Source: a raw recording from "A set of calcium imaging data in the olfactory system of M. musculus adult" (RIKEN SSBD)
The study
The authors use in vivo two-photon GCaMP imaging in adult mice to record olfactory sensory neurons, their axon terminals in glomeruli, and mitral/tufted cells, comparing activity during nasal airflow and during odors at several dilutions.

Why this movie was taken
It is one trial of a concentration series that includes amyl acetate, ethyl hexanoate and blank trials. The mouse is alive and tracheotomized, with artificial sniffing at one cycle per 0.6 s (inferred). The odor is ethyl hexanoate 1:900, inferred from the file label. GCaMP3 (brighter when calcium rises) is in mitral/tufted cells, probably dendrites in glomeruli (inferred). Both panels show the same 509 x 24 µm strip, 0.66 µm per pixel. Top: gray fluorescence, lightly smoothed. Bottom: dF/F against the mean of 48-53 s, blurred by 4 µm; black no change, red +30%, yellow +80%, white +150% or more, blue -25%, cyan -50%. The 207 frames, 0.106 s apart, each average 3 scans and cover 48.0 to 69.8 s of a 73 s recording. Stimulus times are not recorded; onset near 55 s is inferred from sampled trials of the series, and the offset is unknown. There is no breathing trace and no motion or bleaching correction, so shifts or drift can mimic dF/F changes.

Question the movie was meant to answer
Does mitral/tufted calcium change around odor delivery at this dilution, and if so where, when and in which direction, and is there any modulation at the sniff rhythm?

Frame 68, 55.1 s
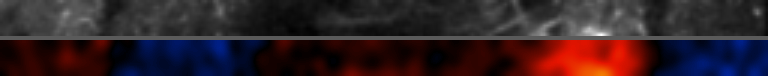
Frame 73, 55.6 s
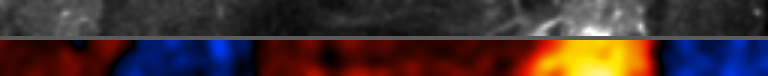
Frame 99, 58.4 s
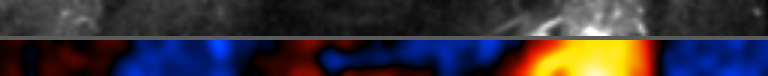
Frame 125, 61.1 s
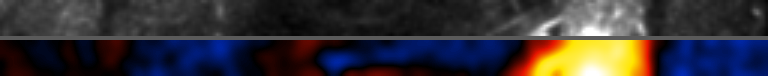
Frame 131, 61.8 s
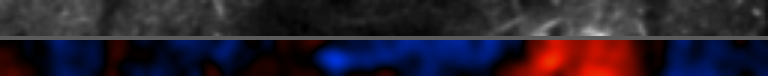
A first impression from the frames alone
Two glomeruli lose their sniff rhythm along with their mean calcium. Seen: as the responder rises, both fall to about -11 to -15%, and their sniff swing shrinks from about ±6-7% to about ±1%, while the responder shows a clear pulse for every sniff and sharp landmarks stay put. Established: output-cell suppression often accompanies reduced glutamate input, and airflow alone can entrain sensory axons. Inference: the odor may cancel the airflow-driven input to these glomeruli, for example by acting on their sensory neurons, instead of subtracting a constant inhibition from an intact rhythm. Strong shunting inhibition, or a floor in the GCaMP3 signal at low calcium, could also flatten the swing. The background asks about direction and rhythm but does not predict that they vanish together.

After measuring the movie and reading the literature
Odor nearly stops the sniff pulse in bystander glomeruli
In one mouse given artificial sniffs, an odor that strongly excites one glomerulus nearly erases the small calcium pulse that each sniff produces in two others, and their average calcium falls along with it; where the pulse is blocked was not tested.

Untested first: no axon, glutamate or drug data exist for these glomeruli, so where the pulse is blocked is unknown.

Each artificial sniff evokes a small calcium pulse in output-neuron tufts even before odor. During ethyl hexanoate its amplitude falls from 6.6 to 2.7% in the glomerulus across the dim region and from 5.7 to 1.2% beside the responder, while means drop 11-12% and the responder's pulse grows fivefold. The picture is stable to a fraction of a pixel and unsaturated, every piece of both glomeruli agrees, and scan averaging costs only 5% of the swing, before and during odor alike.

Across four odor movies, 8 of 8 suppressed glomerulus-trials keep only 5-26% of their swing; in the one blank the same three glomeruli keep 71-115%. This is three glomeruli in one mouse, one trial per condition, and the blank is not inert.

Swing and mean covary in 8 of 8 (r 0.89-0.99, non-overlapping windows). In the 6 trials tested, calcium after the last normal pulse decays with a time constant of 0.32-0.37 s, like the fall inside an ordinary sniff cycle (0.26-0.39 s), and the swing is 71-96% of what pure pulses would give for the calcium lost. So most of the lower mean is missing pulses. The first reader's rejection of constant subtraction from an intact rhythm is supported here.

Several measurements limit this. With ethyl hexanoate the distant glomerulus would reach zero swing only at -17 to -19%, deeper than it went, and after amyl acetate it sinks to -20 to -22%, so calcium can fall beyond pulse loss. That depth argues against an indicator floor there, but a floor is not excluded in the other glomerulus. Two other regions lose 36-63% of swing without a matching fall in mean. In one amyl acetate movie a suppressed region falls about a second before its neighbour. The estimates assume a linear indicator.

The step to sensory neurons remains inference. Bulbar silencing gives the same line and decay. Published evidence is split: glutamate input falls with nearly every suppressed output response (PMC8059884), while suppression survives GABAB block but not glutamate receptor block (PMC8578712) and scales with excitation across glomeruli (PMC11908152). I put bulbar causes at about 55%, peripheral 30%.

The probable source (Iwata and colleagues 2017, inferred) was not readable; its baseline airflow rhythm is known second-hand. Odor suppression of ongoing output activity is already known. What remains is a clean quantitative case. The deciding test is axon calcium or glutamate in these glomeruli under the same sniffs.

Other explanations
1. Odor cancels airflow drive in sensory neurons (first reader). For: loss within about one sniff in G2 and G4; odor-specific in G2. Test needed: axon calcium or glutamate; cannot be run here. About 30%.
2. Bulbar inhibition, shunting or rectified, or loss of external tufted drive. For: it accompanies a strong neighbouring response, and a threshold that silences cells gives the same mean-swing line. Test needed: GABA block; cannot be run. About 55%.
3. Constant subtraction with intact rhythm. Against: amplitude 5-26% in 8 of 8. Under 5% there.
4. GCaMP3 or display floor. Against in G2: it later falls to -20 to -22% after amyl acetate, unless focus or background changed. Not excluded in G4. About 10% as sole cause; partial compression likely.
5. Motion, focus, bleaching. Against: sub-pixel stability, recovery, simultaneous rise elsewhere. Under 3%.
6. Changed nasal flow at the valve. The blank is not inert: G4 falls 7% and keeps 71% of swing, the responder region keeps 75% with hardly any mean change, G1 and the dim region rise. So a minor part of the loss may not need odor; as main cause under 5%, since the odor responder's pulse grows and G2 keeps 115% in the blank.

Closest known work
Nearest opened: PMC8059884 (passages), Moran 2021. Same: suppressed mitral/tufted calcium, nearly always with reduced glutamate, read as loss of ongoing drive. Left as new here: the joint fall of odorless-sniff swing and mean, and decay timing that matches missing pulses, in 3 glomeruli of one mouse.
- PMC8578712 (passages opened): suppression persists under GABAB block and vanishes with APV+NBQX. Speaks against GABAB presynaptic inhibition; does not test receptor-level inhibition.
- PMC6597857 (passages opened): odor suppresses ongoing output activity under artificial inhalation, at 0.25 Hz, detectable only when ongoing activity is high.
- PMC7378796 (passages opened): respiration locking without odor in sensory and output neurons.
- PMC11908152 (passages opened): more excitation goes with more suppression across glomeruli.
- PMC7335155 (passages opened): antagonism and inhibitory responses in sensory neurons.
- PMC13116878 (passages opened): basal glomerular activity depends on airflow.
- PMC6367436, PMC3610170 (passages opened): lateral inhibition by respiration phase; sniff-locked output calcium.
Inagaki 2020 and Economo 2016 were seen only as citations.

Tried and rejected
- Overlapping-window correlations were replaced by non-overlapping ones.
- Sniff-locked motion: at most 0.11 px in any movie. Saturation and repeated frames: absent.
- One small part of a glomerulus carrying the loss: rejected in G2 and G4 by 15-px pieces. Responder pieces under amyl acetate vary more (0.03-0.44).
- Processing: averaging 3 scans lowers a 1.67 Hz swing by 5%, equally before and during odor; the 4 µm blur is also constant in time. The unsubtracted detector offset shrinks all percentages but not the before/during ratio of swing. The 48-69.8 s excerpt holds baseline and recovery, though G4 recovery is only just complete. Excerpting and averaging could not create the loss; blur and out-of-focus light could supply the residue and mix signals in G1 and the dim region.
- Gray-panel percentages (-25%) not used: its black level inflates them.
- Absolute brightness not compared across movies: contrast scaling differs.
- The shuffle threshold ignores autocorrelation and is only a rough guide.
- Timing against: in the 1:2700 amyl acetate movie the suppressed responder region starts falling about 1 s before G4 (a check plot), so onset is not shared in every trial; that side also moves.

